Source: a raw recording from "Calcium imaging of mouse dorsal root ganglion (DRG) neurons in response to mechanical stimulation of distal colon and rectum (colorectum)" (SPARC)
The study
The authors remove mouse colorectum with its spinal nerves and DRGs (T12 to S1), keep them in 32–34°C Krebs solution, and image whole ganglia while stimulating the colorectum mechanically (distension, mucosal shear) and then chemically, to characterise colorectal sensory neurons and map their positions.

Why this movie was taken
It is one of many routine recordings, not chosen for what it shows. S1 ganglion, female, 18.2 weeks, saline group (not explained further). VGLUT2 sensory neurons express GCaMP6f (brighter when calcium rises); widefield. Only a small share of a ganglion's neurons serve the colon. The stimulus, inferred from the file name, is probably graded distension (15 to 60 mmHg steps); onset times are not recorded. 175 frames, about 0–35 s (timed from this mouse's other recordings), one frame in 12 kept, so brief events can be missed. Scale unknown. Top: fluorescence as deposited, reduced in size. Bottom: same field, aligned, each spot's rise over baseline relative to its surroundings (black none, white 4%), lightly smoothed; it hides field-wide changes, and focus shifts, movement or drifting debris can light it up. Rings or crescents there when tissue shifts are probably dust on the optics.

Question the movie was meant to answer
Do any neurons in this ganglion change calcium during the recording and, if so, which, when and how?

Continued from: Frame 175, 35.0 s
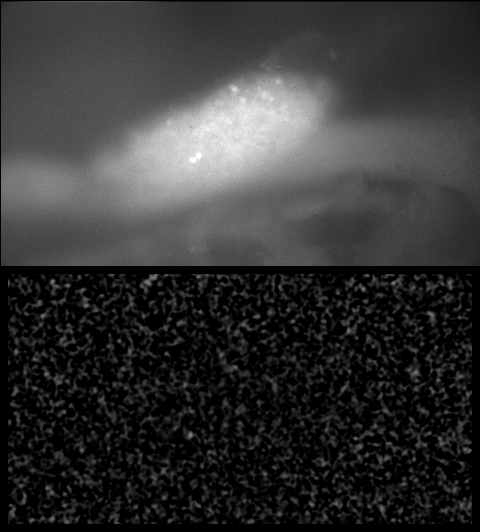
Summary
The S1 ganglion holds the cell bodies of sensory neurons. Spikes from the periphery are known to open calcium channels in the soma, so GCaMP6f brightens during firing and dims as calcium is cleared. Most VGLUT2 neurons here showed no detectable change; a few did, at different times.

The ganglion was pulled aside and released four times, by growing amounts, at about 5.6–10.6, 12.1–17.0, 18.7–23.6 and 25.1–30.1 s. These are probably the distension steps: published work on this preparation used four 5 s steps (PMC6513768).

One mid-ganglion neuron rose from 2.0 s, before any pull, held 4–5% until 8 s and faded by about 13 s. A second nearby rose from 13.1 s, stayed raised until the third step ended at 23.5 s, and rose again from 28.8 s to the end. This includes the cell first described as a right-hand soma. A soma beside the bright pair gave brief transients: one near 9 s, four in the second step, a train in the third, four in the fourth, none in the pauses, and two afterwards (32.4 and 34.6 s). A small soma near the right-hand end flashed at 0.2, 12.7, 27.4 and 29.4 s. Weaker signals came from an edge soma (0–2 s) and lower-flank patches (1.6, 6.4 and 29–30 s).

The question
Yes. Three neurons clearly change calcium: the first mid-ganglion neuron (2–13 s), the second (13–23.5 and 28.8–35 s) and the soma beside the pair (9–35 s). All stay fixed while the tissue moves, and sites around the pair show nothing similar. The small right-hand soma is probable, and the edge and flank signals are weaker.

The soma beside the pair is the best candidate for a colorectal afferent. It fired mostly within the steps, and its first spike came about 3 s, 0.6 s, 0.3 s and under 0.3 s after the four onsets. In a second distension recording of this ganglion it also fired first about 3.5 s into the first step, though there it kept firing through later pauses. It also fired after the last step here, and before any movement in a shear recording, so it has some spontaneous activity. The first neuron is probably not driven by distension. The second is only partly aligned with the steps. Pressure was not recorded, so step timing is inferred from movement, and brief events may be missed.

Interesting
1. The soma beside the pair responded sooner as the tissue was pulled further, yet fired most in the third step, not the fourth. Adaptation, fatigue of the ending or a relaxing gut wall could explain this. I am fairly confident of the order, less of the cause. Recorded pressure with steps in random order, plus single-fibre recording, would test it.

2. Two near neighbours behave differently: one holds a long plateau that begins before any pull, while the other rises slowly and outlasts some steps. The first may be spontaneously active or serve another organ. My confidence is moderate. Recordings without stimulation, nerve block or tetrodotoxin, and retrograde labelling from the colon would separate these.

3. The steadily bright pair never changes convincingly, although its neighbour does. High resting calcium, strong GCaMP6f expression or poor health could explain this. I am unsure which. Lifetime or ratiometric calcium imaging, a viability dye and a high-potassium challenge would separate them.

